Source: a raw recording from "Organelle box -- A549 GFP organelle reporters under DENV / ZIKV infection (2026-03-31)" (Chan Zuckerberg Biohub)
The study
Live human A549 lung adenocarcinoma cells, each well carrying one GFP-tagged organelle marker (six markers in all), were imaged in 3D every 6 h under four conditions: two uninfected replicate wells, Dengue virus and Zika virus. The collection allows organelles to be compared over time with and without infection.

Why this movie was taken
It is one uninfected control field (well A5) of the CLTA set, which has 18 uninfected, 9 Dengue and 9 Zika fields. It was not chosen for what it shows. Left panel: GFP-tagged CLTA, a marker for clathrin-coated vesicles, as a maximum projection that may not span the whole cell depth, shown with gamma 0.7 and fixed contrast; the brightest parts can saturate. Right panel: label-free phase of the same field, one plane, reconstructed from brightfield. Scale 0.352 µm per pixel, so each panel is about 210 µm wide. Only 4 frames, at 0, 6, 12 and 18 h after the first, so cells can move, divide or detach unseen between frames. No correction for bleaching, drift or focus was added. Fields of one well may overlap.

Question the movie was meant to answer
How do the CLTA-GFP distribution and the cells' shape, number and position compare across 18 h without virus, as a baseline for the infected wells?

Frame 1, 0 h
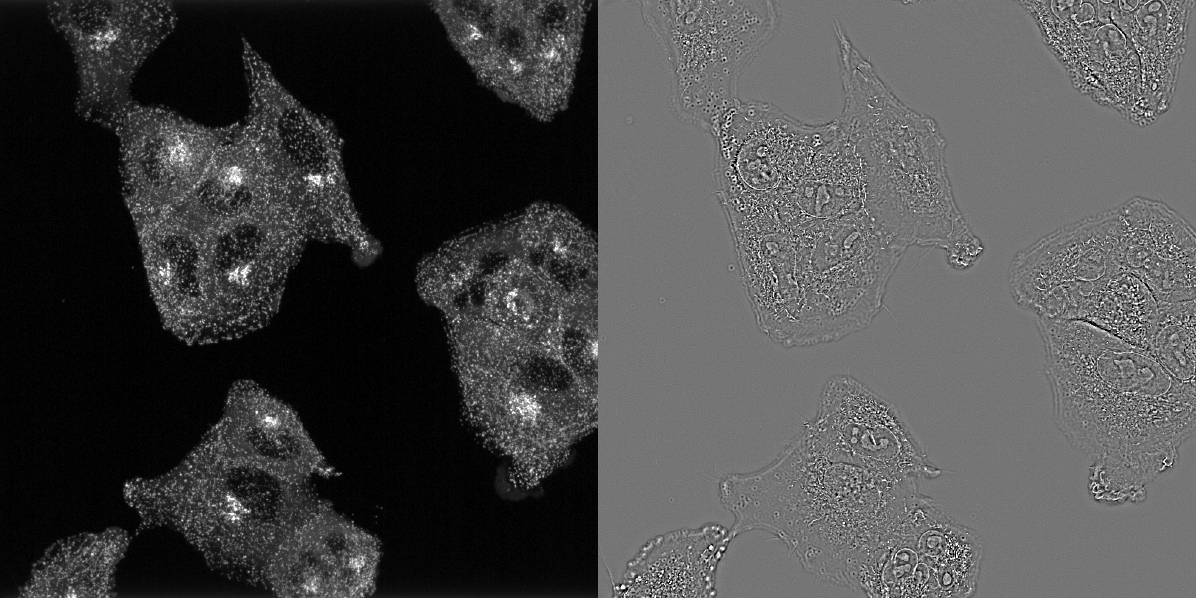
Clathrin builds coats that bend membrane into vesicles. Three heavy chains, each with a light chain such as CLTA, form a triskelion, and triskelia assemble from a cytosolic pool into lattices at the plasma membrane for endocytosis, and at the trans-Golgi network and endosomes for sorting. In other cells, endocytic pits last about a minute and flat plaques several minutes (PMC2731173), so frames 6 h apart sample a steady state rather than following single vesicles. Dengue and Zika commonly enter cells through clathrin-coated pits; this uninfected field shows how far clathrin and cell behaviour drift without virus.

At the start, these A549 cells are spread and adherent, grouped in small epithelial islands with bare substrate covering about 60% of the field. CLTA-GFP marks all three pools: puncta scattered out to the cell margins, probably largely surface pits and endosomes; a dense cluster beside most nuclei, probably trans-Golgi and nearby endosomes; and a diffuse cytosolic haze. Nuclei exclude the haze, and the puncta over them probably lie on membrane above or below. No cell is fully rounded, but one compact cell within the right-hand island shows no nuclear outline in phase and no haze-free nucleus; it may be near mitosis or simply thick enough for cytoplasm to hide the nucleus. At a few island edges, cells extend lobes with haze but few puncta, probably fresh blebs or ruffles containing cytosol but few assembled coats. Elsewhere phase shows intact nuclei and granular cytoplasm, consistent with healthy cells.

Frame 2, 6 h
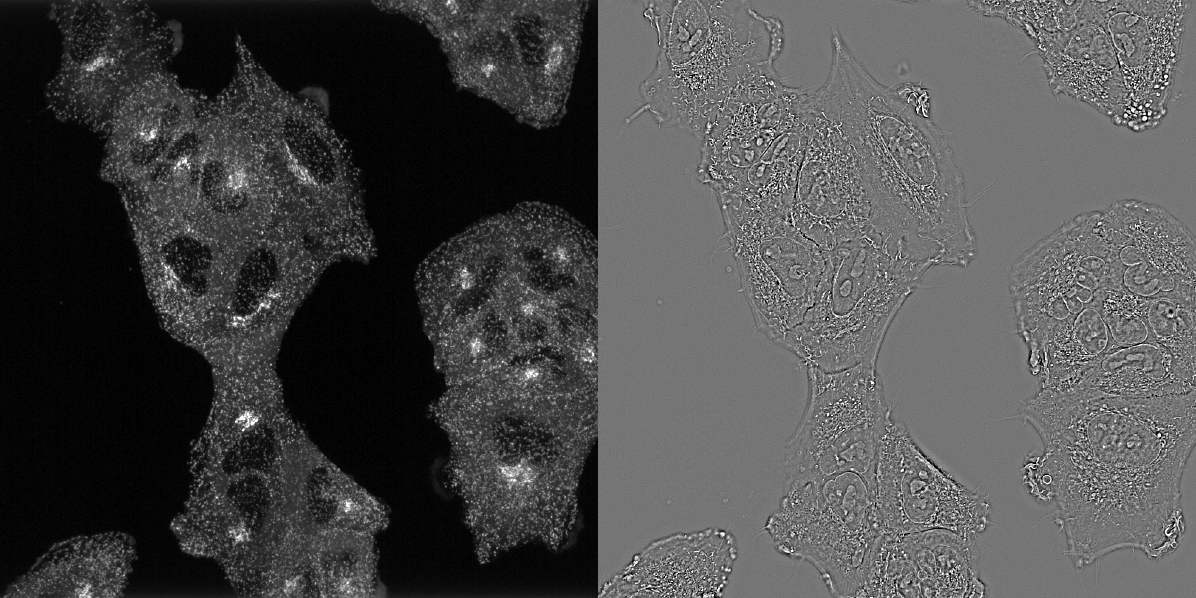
The cells crawl and make new contacts while keeping their clathrin organisation. The central and lower islands have joined across what was about 13 µm of bare substrate. Phase shows a boundary across the neck, so this is cell-cell contact rather than fusion. That boundary lies close to the lower island's earlier tip, so the central island's cells probably covered most of the distance. The smoothly concave free edges suggest actomyosin tension; in other epithelia, concave edges favour contractile cables and convex edges favour crawling (PMC12527913).

The right-hand and central islands now hold more, smaller nuclei, most with their own CLTA cluster. In the right-hand island, small nuclei with separate clusters occupy the region of the compact cell whose nucleus was hidden, and at the central island's upper left a pair replaces one large round nucleus. Unseen divisions probably account for both, though cells may also have entered from outside the field or shifted within the islands.

Several perinuclear clusters have been remodelled; two central-island cells now carry them as bands along the nucleus, probably because the Golgi ribbon rearranges as cells change shape. Peripheral puncta remain abundant, so coat assembly appears maintained. The puncta-poor lobes have vanished at their old sites and appeared at others, supporting transient blebs or ruffles.

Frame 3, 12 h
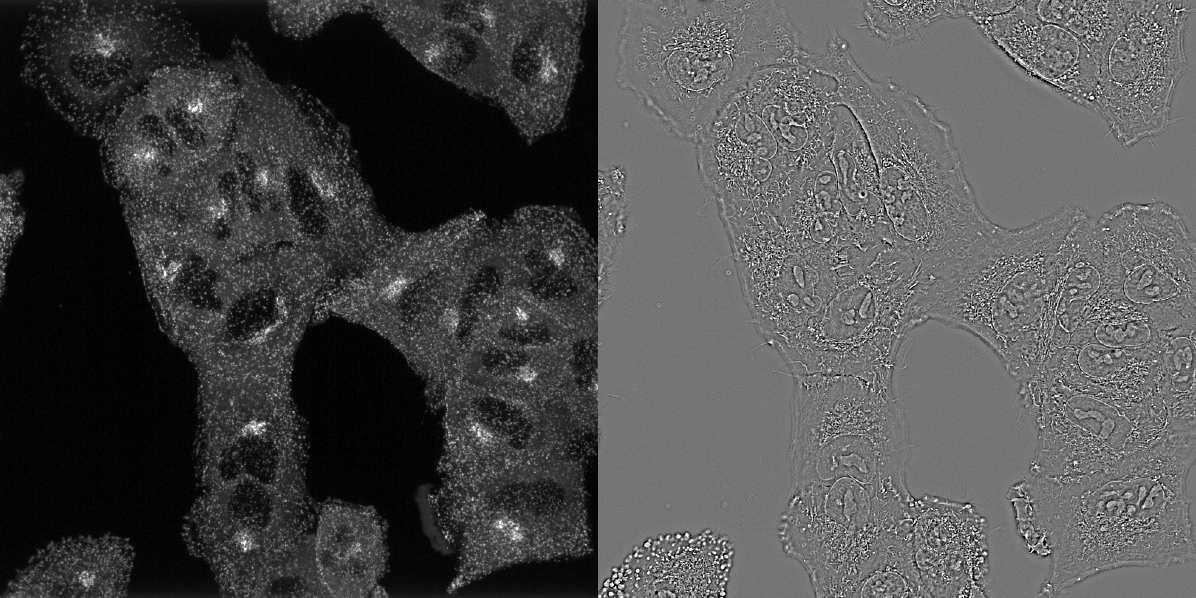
The right-hand island has now joined the central one, closing a gap of roughly 15 µm at its narrowest. A cell at the right-hand island's edge spans the gap, its perinuclear CLTA cluster on the side of the nucleus facing the central island. Migrating cells often turn the Golgi forward, as over half of wound-edge HeLa cells do (PMC5201024), so this cell probably polarised as it crawled across, though its path was not sampled. The earlier neck has widened from about 23 to 33 µm, and phase still resolves its boundary, supporting a lasting contact without fusion.

Cell number is also rising. In the middle of the central island, two neighbouring nuclei, each with its own CLTA cluster and a phase boundary between them, lie where one nucleus with one cluster lay at 6 h, so that cell probably divided unseen and each daughter holds a perinuclear compartment. Another cell has edged in from outside the field on the left, showing that immigration contributes.

CLTA puncta remain abundant across the bridge and perinuclear clusters persist, so neither movement nor new contacts visibly disrupt coat assembly. The band beside the central island's upper-right nucleus is now a compact cluster, while the one below the lower nucleus remains.

The compact cell in the lower island still has a brighter haze than its neighbours, probably because it is thicker. The right-hand island's lowest cell has moved about 25 µm yet again bears a puncta-poor lobe on its side facing the bare patch, so such lobes persist or recur at that margin as the cell moves; the crinkled phase texture favours a ruffle over a bleb.

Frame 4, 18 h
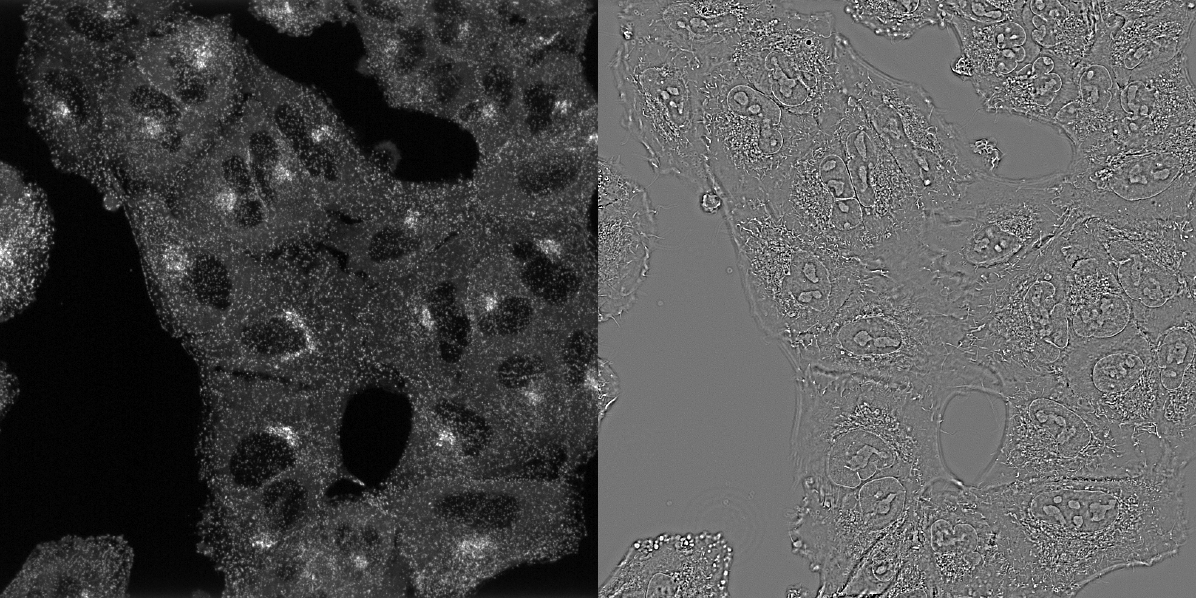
The cells join the islands into one connected sheet, and coverage of the field rises from about 58% to 73%. Cells of the lower and right-hand islands have met beneath the large bare patch, reducing it to a smooth oval hole about 25 by 35 µm, and cells between the upper-right group and the right-hand island now connect the two. Crawling probably brings the edges together, while actomyosin tension may smooth the hole's rim. Narrow CLTA-poor slits among the central cells may be incomplete contacts or very thin lamellae, since phase shows no clear open gap there.

The upper-right group has many more nuclei, from unseen division, immigration or both. Immigration is visible on the left: the cell that edged in by 12 h has advanced and a second has appeared. If the nucleus in the bridge is the same cell's, its CLTA cluster no longer faces the central island, as expected if polarity relaxes after contact. The band below the lower central nucleus now curves around its side. The compact lower cell has spread, its lobed nucleus now sharply outlined; its haze has dimmed at the free margin but stays bright around the nucleus, so thickness remains a plausible but unproven explanation.

Puncta and perinuclear clusters persist throughout, so this baseline couples extensive crowding and cell rearrangement with stable clathrin organisation. Individual puncta are dimmer than at the start by nearly a third; bleaching or flattening is likelier than coat loss, because their spread through the cells is unchanged. Puncta in the cell entering from the left are about twice as bright as those in the sheet, which fits less prior bleaching, greater thickness or higher expression.

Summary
Clathrin triskelia, each carrying CLTA light chains, cycle between the cytosol and membrane coats at the plasma membrane, endosomes and trans-Golgi network. Coats usually turn over within minutes (PMC2731173), so the recurring CLTA-GFP pattern is a steady state, not the survival of individual vesicles.

At 0 h, spread A549 cells formed separate islands with scattered puncta, perinuclear clusters (probably trans-Golgi and nearby endosomes) and diffuse cytosolic signal. By 6 h the central and lower islands had met, and by 12 h a cell bridged the central and right-hand islands. By 18 h the lower and right-hand islands had met, enclosing an oval hole, and the upper-right cells had joined the sheet. Phase still resolved cell boundaries, so the cells adhered without evident fusion. Cell cover rose from about 40% to 73% of the field, and nuclei from roughly 20 to 30. Paired nuclei with separate CLTA clusters replaced single nuclei within the central island, pointing to unseen divisions, while cells appearing at the left edge show immigration. Perinuclear clusters changed shape and position as the cells crawled and crowded, but the overall clathrin arrangement persisted.

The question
This movie answers the question partly. All four frames show peripheral puncta, perinuclear clusters and diffuse CLTA-GFP in most cells, so the distribution is qualitatively stable without virus. Cell number and position are not: 0 h shows separate islands, 6 and 12 h show new bridges, and 18 h shows one connected sheet with more nuclei and about a quarter of the field still bare. Cell shape varies with spreading and crowding. An infected-well comparison should therefore match local density as well as time.

CLTA-GFP brightness is not a flat baseline. Puncta contrast falls at every step, by about 31% over 18 h, and by about 20% in each of three other uninfected fields and one Zika field, so dimming alone is not a sign of infection. Bleaching, flattening, focus or partial depth coverage could cause it. One field sampled every 6 h gives neither vesicle dynamics nor division rates.

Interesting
1. The lower cell of the central island carries CLTA in a band or crescent along its nucleus from 6 to 18 h, while a neighbour's band became compact by 12 h. The Golgi ribbon may stay stretched in some cells. I am moderately confident of the pattern, less of the cause; imaging trans-Golgi, centrosome and endosome markers every few minutes would test it.

2. Crinkled marginal lobes repeatedly contain diffuse CLTA but few puncta, and the right-hand island's lowest cell bears one on the side facing the bare patch at both 6 and 12 h although it moved. They may be ruffles with few assembled coats, though thickness or focal depth could hide puncta. Confidence is moderate; fast volumetric imaging with membrane, actin and AP2 markers would distinguish these.

3. The lower-left cell nearly touches the lower island at 0 h but is clearly separate by 6 h and stays isolated, while other islands join. Some cells may form weaker junctions or retract. Confidence is low because contact at 0 h is slight and the separation was unsampled; E-cadherin imaging with minute-scale tracking would test it.

